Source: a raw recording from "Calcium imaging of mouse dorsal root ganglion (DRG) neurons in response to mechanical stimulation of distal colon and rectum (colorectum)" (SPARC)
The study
The authors keep mouse colorectum, spinal nerves and dorsal root ganglia (DRG) connected ex vivo in warm Krebs solution, stimulate the colorectum mechanically (distension, mucosal shear) and then chemically, and image which DRG neurons respond and where they lie.

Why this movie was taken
It is one of many recordings made to survey responses ganglion by ganglion. It shows the S1 DRG of mouse 20200910 (saline group; sex and age not given) in widefield. VGLUT2 sensory neurons express GCaMP6f (brighter when calcium rises). The file name indicates graded colorectal distension, 15 to 60 mmHg; onset times are not recorded. 'Lyr2' is unexplained, possibly a focal layer. Only a small share of the neurons serve the colon. Left: fluorescence, reduced in size. Right: same field, aligned, showing local rise over baseline relative to surroundings (black none, white 7%), lightly smoothed; changes shared by the whole field are hidden, and movement, focus shifts, debris or dust can light up. The 175 frames are one in 7 of 1225, so brief events can be missed. No time stamps (complete recordings of this series last about 30 to 35 s); scale unknown. The recording was not chosen for its content and may be uneventful.

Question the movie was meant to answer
Do any neurons in this ganglion change calcium during colorectal distension, and if so, where and when?

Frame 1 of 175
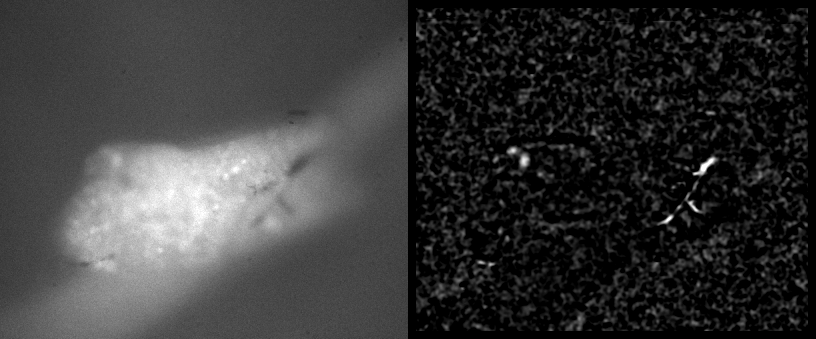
The S1 dorsal root ganglion holds the cell bodies of sensory neurons, each with an axon that splits into a branch to the periphery and one to the spinal cord. A few of these neurons serve the colorectum. When distension stretches the gut wall, mechanosensitive endings there depolarise and fire. Spikes that reach the soma open voltage-gated calcium channels, so GCaMP6f in VGLUT2 neurons should brighten within a fraction of a second and fade more slowly as calcium is pumped out or taken up by organelles. The experiment asks which somata do this as pressure rises.

At present most of the ganglion looks quiet. Its packed neurons merge into a widefield glow beside a paler nerve or root, and the few brighter somata toward the tapered end show no matching rise, so their brightness probably reflects resting calcium, indicator level or focus. Two rounded spots in the lobe at the blunt end do exceed baseline; they could be active neurons, but one frame cannot exclude tissue movement. The branched line near the tapered end follows dark streaks, perhaps a vessel, pigment cells or debris, and its shape suggests displacement rather than somatic calcium. Nothing here shows whether distension has begun.

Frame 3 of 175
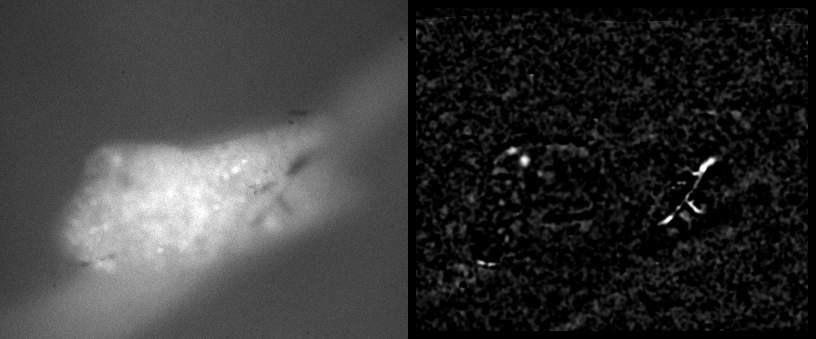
No new neuron has visibly joined in, so there is still no sign of a distension response. If the recording ran for its usual 30 to 35 s, only about 0.4 s has passed. GCaMP6f in a soma that had just fired could still be bright after that time, so persistence alone does not separate a calcium signal from displaced tissue.

The two spots in the blunt lobe now look less alike. The inner one stays compact, rounded and steady, as a single active soma would, although a bright cell shifted slightly from its baseline position could look the same. The outer one merges into a faint rim along the lobe's margin, which suggests a small shift or focus change of the ganglion edge rather than firing. The branched line and the short streak beside dark material at the lower margin hold their shape, which also fits displacement. A rise and decay in the inner spot would strengthen the case for a neuron.

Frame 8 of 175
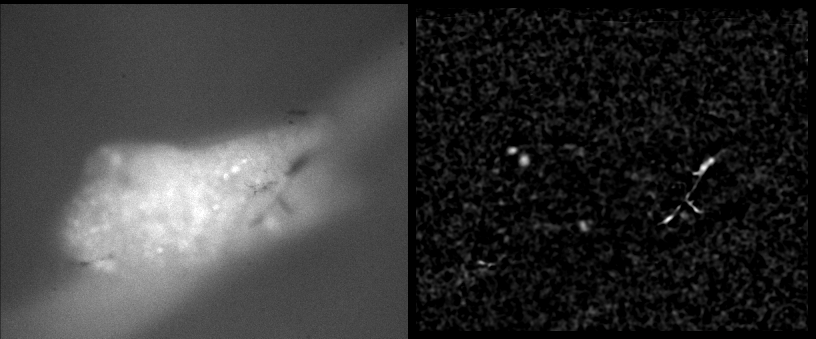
A third candidate neuron switches on in the lower middle of the ganglion, the best sign of activity so far. Its fluorescence steps up by roughly 2 to 3% within about one sampled frame, near 0.2 s, and is still raised about 0.7 s later. That fits spikes reaching the soma and opening calcium channels. Displacement explains it poorly, because the rise comes while the ganglion is still; the whole field begins to shift only at the end of this interval.

As the shift starts, the two spots in the blunt lobe dim a little and the rim and branched line weaken. The outer spot now stands alone as a compact body, so both could be cell bodies. Dimming in step with a line that follows dark material suggests tissue leaving its starting position or focus rather than calcium falling.

The shift could be a first pressure step tugging the ganglion through its nerve. If so, this neuron began to fire about 0.7 s before the gut moved, which favours spontaneous firing unless movement lags pressure.

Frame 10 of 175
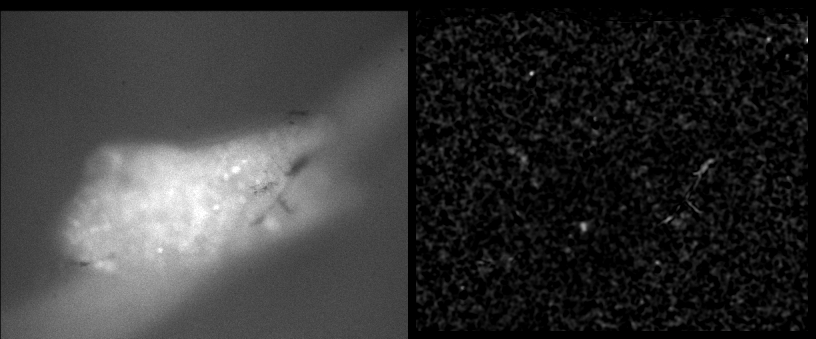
The ganglion is pulled away from its starting position while the neuron in its lower middle keeps its calcium raised. Within about 0.4 s the field shifts by about one and a half soma widths. In a second distension recording of this ganglion the tissue shifts at the same point in the run, so this is probably the first pressure step, acting through the nerve. Published recordings from such a preparation used timed 5 s steps of 15, 30, 45 and 60 mmHg (PMC6513768).

The neuron peaks midway through the shift and is still bright about 1.1 s after it appeared. GCaMP6f in DRG somata usually takes 1 to 2 s to recover (PMC6513768), so a few spikes would be enough. Its rise began before the shift, so stretch does not obviously explain the onset.

The two bodies in the blunt lobe sink almost to background in step with the branched line, which cannot be a soma. They are best read as cells carried out of position or focus. No further somata join; the new pinpoint signals outside the ganglion are probably dust on the optics.

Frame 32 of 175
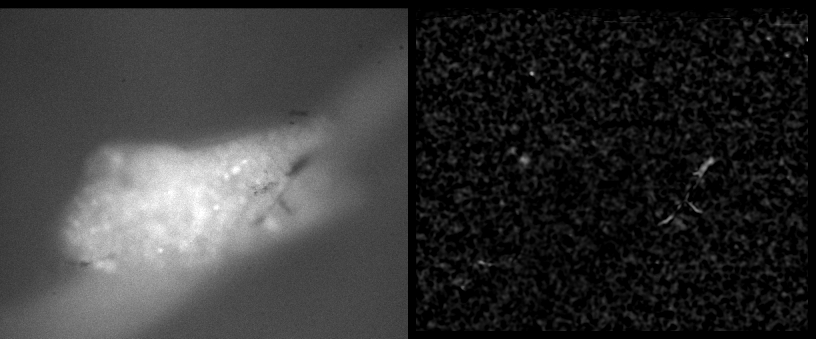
The neuron in the lower middle of the ganglion ended its calcium transient soon after the pull, and no other soma responds while the ganglion stays displaced. Its signal falls from near peak to background within about 0.5 s and stays off for at least the next 3.5 s, as GCaMP6f can when a soma stops firing and clears its calcium. The whole episode lasted about 1.5 s.

The displacement is held for about 4 s and then begins to reverse, close to the length of a published 5 s pressure step. A slowly adapting colorectal afferent should have fired through that hold, and a rapidly adapting one should have started with it. This neuron began earlier and stopped soon after, so spontaneous firing now looks likelier than a distension response.

The other signals look mechanical. A patch over the bright body beside the dark branches and a faint spot in the blunt lobe arise with the displacement. As the tissue starts back, the branched line, a rounded lobe body and the streak at the lower margin reappear.

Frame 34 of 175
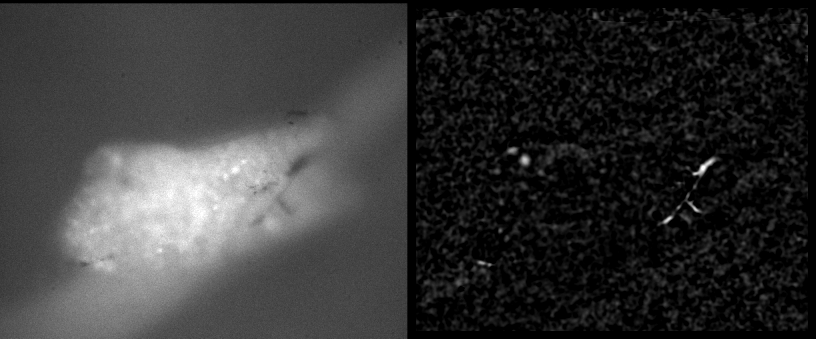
The ganglion relaxes back toward its starting position, as it would if the first pressure step had been released, and no soma shows a convincing new calcium transient. The return is fast and then slows. Over about 0.4 s the two bodies in the blunt lobe brighten together with the branched dark structure and the streak at the lower margin, while a faint arc appears along the ganglion's edge. This is the pattern seen before the pull, so it marks the resting position.

Independent neurons would rarely fire and fall silent in step with a vessel or debris, which strengthens the focus and displacement reading for both bodies. An afferent excited by unloading of the gut wall would be expected to light up now, and none does. The lower-middle neuron stays near baseline, so the resting position alone does not make it bright, and its earlier transient needs another explanation.

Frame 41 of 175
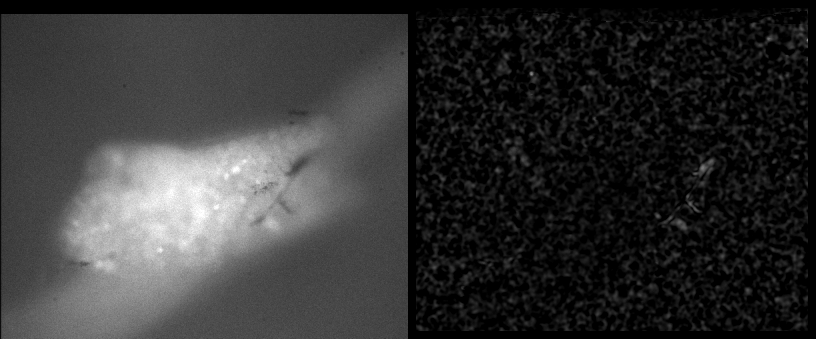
A second, larger pull displaces the ganglion, probably the 30 mmHg step, and no neuron shows a convincing calcium transient at its onset. The tissue rests for about a second, then shifts within about 0.4 s by nearly two soma widths, about a third further than the first time. A larger pull the second time is what ascending pressure predicts.

The two bodies in the blunt lobe stay bright with the branched dark structure and the lower-margin streak during the rest, then fade almost to background with them as the dark branches sharpen. Calcium clearance would usually leave a longer tail and would not erase a vessel or debris signal in step, so both bodies are best read as displaced or refocused cells. The patch beside the branches returns as the line collapses, as in the first hold.

In published recordings, low-threshold muscular afferents answered all four pressures and high-threshold ones answered 30 mmHg and above (PMC6513768). The lower-middle neuron stays silent at this onset, so it resembles neither so far.

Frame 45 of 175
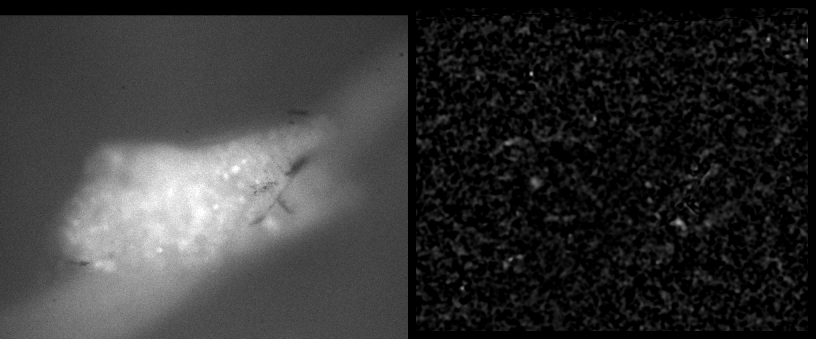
The ganglion settles into its displaced position, and one soma-sized spot inside the blunt lobe becomes a weak candidate for an afferent driven by the stretch. It rises with the movement, is nearly full within about 0.4 s and then stays level. A slowly adapting muscular afferent firing through the pressure step could give such a plateau, and would be the response this experiment is looking for.

Movement remains the likelier explanation. The spot was faintly present in the first hold too. Over the same interval the patch over the bright body beside the dark branches persists, a signal returns at the bright lower margin near the dark streak, and an arc develops along the lobe's edge. An arc that follows the border is hard to explain as somatic calcium, and these signals rise on the same course as the spot. A decay of the spot that outlasts them when the gut is released would favour firing. The lower-middle neuron shows no clear second transient.

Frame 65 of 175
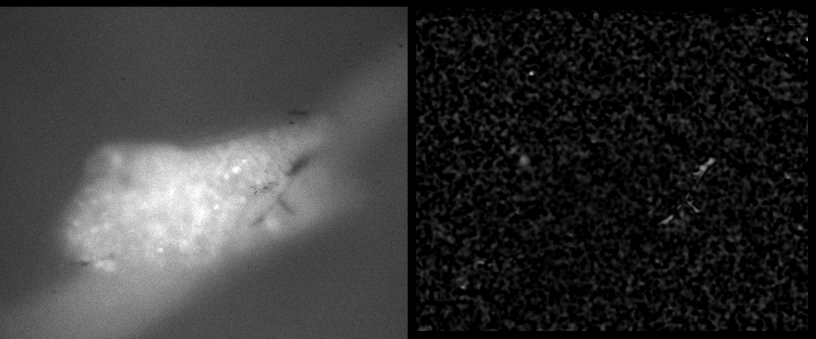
The ganglion stays displaced for about 4 s in all and is then released, and no neuron shows a convincing calcium response to what is probably the 30 mmHg step. During the hold, the candidate soma inside the blunt lobe flickers around a constant level and neither builds up nor adapts. On release it fades on the same course as the crescent over the bright body beside the dark branches and the arc along the lobe's edge. GCaMP6f in DRG somata usually needs 1 to 2 s to recover (PMC6513768), so the lack of a slower tail favours a cell held in focus over an afferent falling silent. A weak response hidden under the movement is not excluded.

As those signals go, the branched line fills in and a faint round body returns in the lobe, beside the lost spot rather than on it. The dark branches blur, so two sets of structures are probably trading focus. This hold is about as long as the first, as timed pressure steps would be. The lower-middle neuron stays silent throughout.

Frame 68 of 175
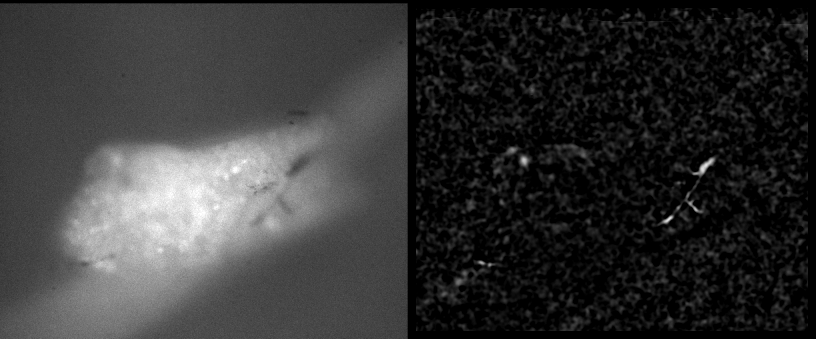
The gut is probably unloaded again, because the ganglion completes its return to the resting position, and no soma gives a calcium signal that can be separated from this movement. Most of the return is abrupt and the rest creeps on more slowly, as stretched gut wall or nerve might when it relaxes, though that is a guess. Within about 0.2 s the inner body in the blunt lobe brightens, the outer one reappears beside it, and the arc along the ganglion's edge and the streak at the lower margin come back. The branched line strengthens with them while the dark branches blur. Neurons loading calcium would not be expected to rise in step with a vessel or debris.

The same set was present at the start and after the first pull, so it marks the unstretched position. The two releases are about 6 s apart, which a timed stimulus would give. The lower-middle neuron again stays at baseline, so neither release has visibly excited it.

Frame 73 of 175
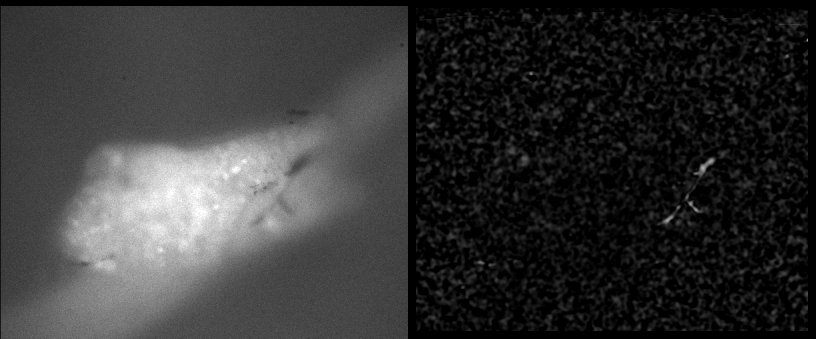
The ganglion rests for about a second and then starts to move a third time, probably as pressure rises to 45 mmHg, and no sensory neuron shows a new calcium transient. Both bodies in the blunt lobe stay nearly level, then drop to near background within about 0.2 to 0.4 s, as the branched dark structure and the lower-margin streak dim and the whole field shifts. The arc along the edge weakens slightly earlier. A joint loss this fast fits movement better than several somata clearing calcium.

Pulls near frames 8, 40 and 73 now begin about 6 s apart, each earlier one held for 4 to 5 s and followed by a short rest. That pattern suits a series of separate pressure steps with brief releases between them. The lower-middle neuron lit up just before the first pull but stays at baseline before the second and third. Its early transient is therefore hard to blame on this movement, and it does not repeat with the stimulus.

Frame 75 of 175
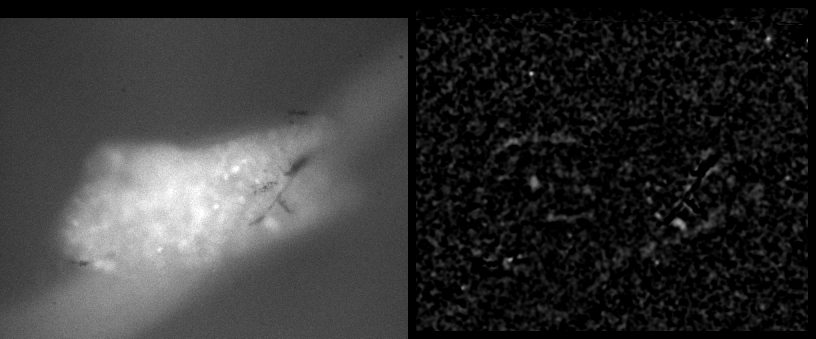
The third pull carries the ganglion further than the second, as a rise to 45 mmHg would, and the cells that light up do so with that movement, so I see no convincing new calcium entry. The field shifts by a little over two soma widths, most of it within about 0.2 s. The branched line collapses as the dark branches sharpen, a crescent appears over the bright body beside the branches, and the soma-sized spot emerges inside the blunt lobe.

Over the next 0.2 s the spot brightens and is stronger than at the same stage of the second hold, as a pressure-coding afferent would be. However, the crescent, the arc along the edge, a thin band lower in the ganglion and a faint lower border strengthen with it, so a larger displacement explains the spot as well. A graded afferent response hidden beneath it is not excluded.

The lower-middle neuron shows no clear second transient, although this pressure should recruit both low- and high-threshold muscular afferents.

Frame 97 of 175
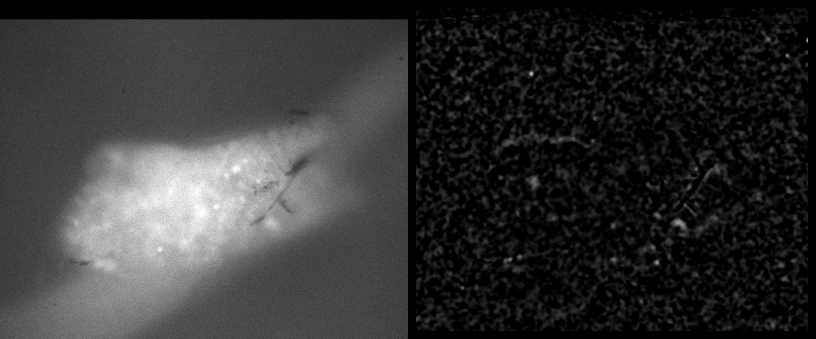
The ganglion stays displaced for about 4 s, probably through the 45 mmHg step, and no sensory neuron shows a convincing new calcium transient. The soma-sized spot inside the blunt lobe flickers around a constant level without building up or adapting, then looks fainter and more diffuse at the end. A slowly adapting afferent firing steadily during maintained stretch could produce such a plateau. However, the arc along the edge and the crescent over the bright body beside the dark branches persist alongside it, so a cell held in a new focal position explains the spot better.

Late in the interval the thin band lower in the ganglion fades and the lower border weakens, which suggests that release is about to follow, after a hold about as long as the previous one. The lower-middle neuron shows no clear second transient. It has now stayed silent through most of a pressure well above the 20 mmHg regarded as noxious in mouse colorectum (PMC6513768), so sustained distension firing has not been demonstrated.

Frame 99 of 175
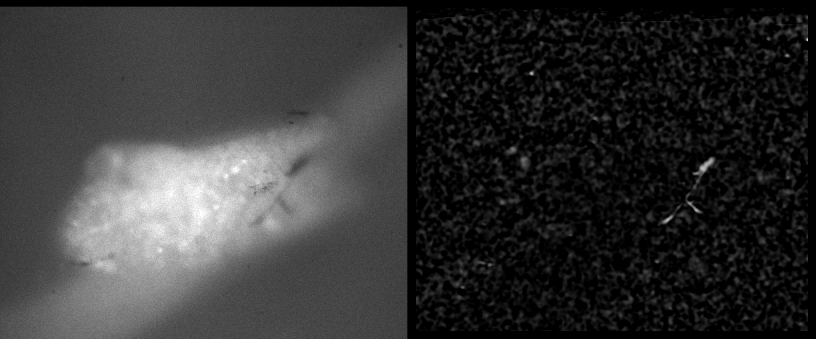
The ganglion swings back toward its resting position, as it would when the third pressure step is released, and no sensory neuron shows calcium entry that can be separated from the movement. The soma-sized spot inside the blunt lobe almost disappears within about 0.2 to 0.4 s, along with the arc and the crescent over the bright body beside the dark branches. After a plateau of several seconds, calcium clearance should have left a longer tail, so this supports a cell leaving focus over a slowly adapting afferent falling silent.

The branched line begins to return in the first step, and the two lobe bodies reappear in the next, as the line strengthens. In between, the lobe shows neither set, as if it were passing through an intermediate focal position.

Returns near frames 32, 65 and 98 are evenly spaced, about 6 s apart. Each ends a larger displacement than the one before, which a pressure series explains and a steady perfusion pulse would not. The lower-middle neuron shows no clear second transient.

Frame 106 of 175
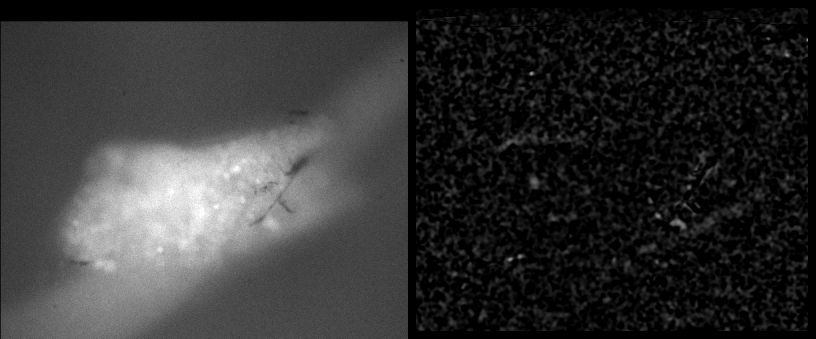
The ganglion rests for about a second and is then pulled away a fourth time, further than before, probably by the 60 mmHg step. No sensory neuron shows calcium entry separable from this movement. The two lobe bodies and the branched line stay bright, dim together over about 0.2 s, and are largely lost in the next step as the dark branches sharpen and the field shifts. In that same step the soma-sized spot inside the lobe returns with the arc, the crescent beside the branches and the lower border.

Pulls near frames 8, 40, 73 and 105 are almost evenly spaced, about 6 s apart, and each is larger than the last. Their number, order and spacing fit the four published pressures (PMC6513768). Colonic motor complexes are too slow to explain them, since in isolated mouse colon they recur every 1 to 3 min (PMC4021129). The lower-middle neuron shows no clear second transient, even at the onset of what should be the strongest stimulus.

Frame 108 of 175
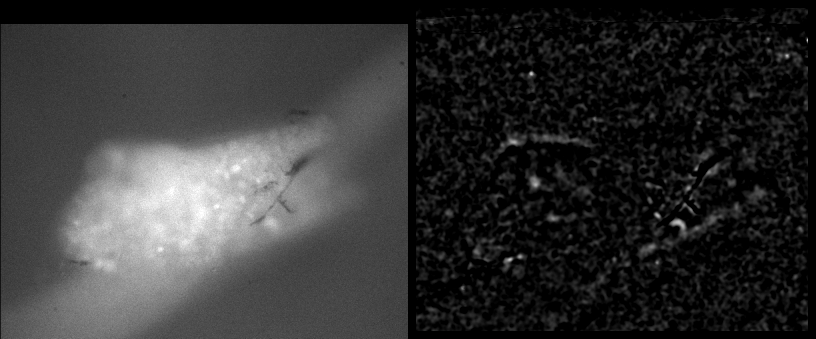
The ganglion completes its fourth and largest pull, about three soma widths and roughly twice the first, and no sensory neuron shows calcium entry separable from that movement. Nearly all the change comes within about 0.2 s and then levels off, as it would once a pressure step has been reached and held. The soma-sized spot inside the lobe brightens in that step, but the arc along the edge, the crescent beside the dark branches, a compact knot in the lower band and the lower border all strengthen with it.

The arc now has a dark band along its inner side, and the branches form a dark line with brighter flanks. Paired gain and loss across a border is what sliding or refocused tissue produces, whereas calcium entry should brighten a soma without such a partner. The small spots that brighten beside the branches are probably cells shifted the same way. Afferents excited by the stretch remain possible beneath these signals, but the lower-middle neuron again shows no clear transient.

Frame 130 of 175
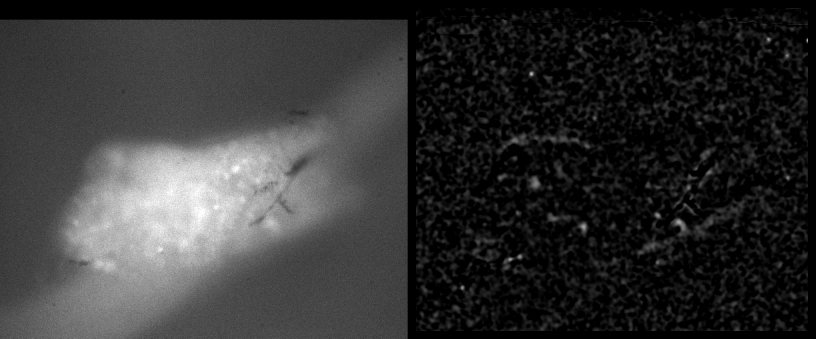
A soma in the lower middle of the ganglion begins a new calcium rise, the strongest candidate since the early transient. It is at background for most of this hold, appears near frame 125, and about 1 s later is compact and clearly brighter. It lies where the first transient did, within about a third of a soma width, so it is very probably the same neuron firing again some 22 s later.

Movement explains it poorly. The rise starts while the displacement is steady, about 1 s before the tissue begins to move back. The arc, the line along the dark branches and the crescent then weaken while this spot persists. Earlier releases brought no such signal.

A signal held for about a second suggests repeated spikes or calcium not yet cleared. The rise comes roughly 3.5 to 4 s into what is probably the 60 mmHg step. An afferent tuned to distension should fire at the onset, and this cell did not fire visibly at any of the four. A delayed response to sustained strong stretch is possible, but spontaneous firing is simpler. The soma-sized spot inside the lobe merely dims with the movement signals.

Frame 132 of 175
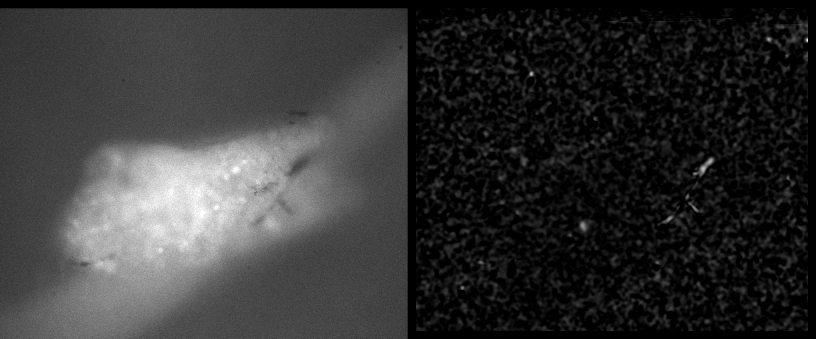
The neuron in the lower middle of the ganglion keeps its calcium raised while the tissue swings back, the clearest separation yet between a soma signal and movement. The swing is probably the release of the fourth pressure step. Within about 0.2 s the spot inside the blunt lobe nearly vanishes, as do the arc and lower border, and the crescent beside the dark branches weakens; by the next sampled frame the branched line has brightened. Through this exchange the neuron stays compact and about as bright. A cell merely brought into focus should have faded with the others.

The early transient straddled the opposite change, starting at rest and outlasting the first pull. Neither event is therefore tied to one focal position or to one direction of stretch. Sustained brightness suggests continuing spikes, or calcium not yet cleared. Starting before the release and continuing through it argues that the unloading did not cause this rise, so spontaneous firing looks likelier than a distension response. A decay is still awaited. No other soma joins in.

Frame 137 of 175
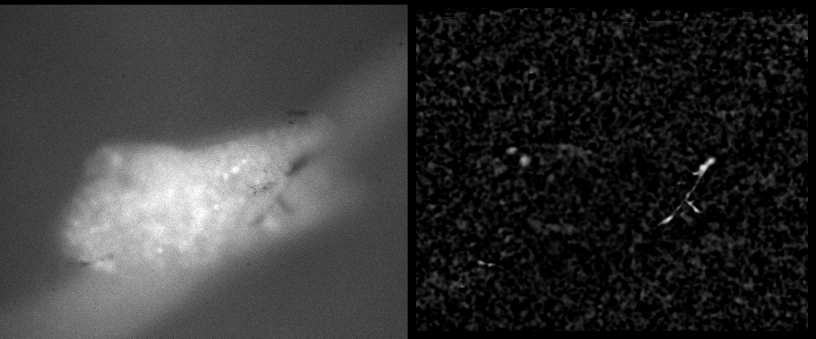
The neuron in the lower middle of the ganglion ends its calcium rise, supplying the decay I was waiting for. Its signal holds for a few sampled frames, then fades to near background within about 0.4 s, as GCaMP6f can when a soma stops firing and clears its calcium. By then most of the tissue's return was over, whereas the refocused spot inside the blunt lobe was lost as the return began. The decay is therefore later than the movement signals, though the tissue is still settling slowly.

This event lasted about 2 s, a little longer than the first, which suggests a short burst rather than firing sustained through a distension step. A rapidly adapting afferent should burst when stretch starts; this burst began late in a hold and ended after the release. Spontaneous firing fits better.

The two lobe bodies reappear as the branched line and lower-margin streak strengthen, the fourth return to the resting position, so they still read as cells carried in and out of focus.

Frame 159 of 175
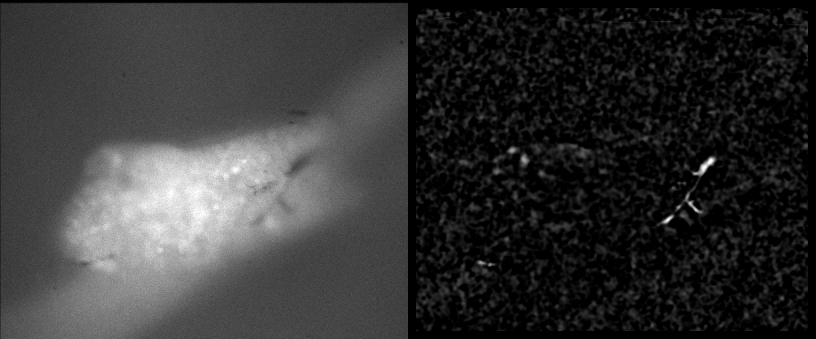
The ganglion stays in its resting position, and no sensory neuron shows a convincing new calcium transient for about 4 s. No fifth pull comes, although the earlier spacing would have put one near frame 138. Four ascending pulls and then rest is what a 15 to 60 mmHg series predicts, so the gut has probably been left undistended since the last release.

The two lobe bodies hold nearly level, as a slowly adapting afferent might during maintained stretch. However, the branched dark structure, the lower-margin streak and the faint arc along the edge are just as steady, and all belong to the unstretched position, so cells lying in focus there explain them better. A weak extra spot beside the bodies comes and goes and is no more than flicker.

The lower-middle neuron stays near background after its second transient, with at most a flicker close to noise near frame 154. No after-discharge follows the strongest step in any soma that can be resolved.

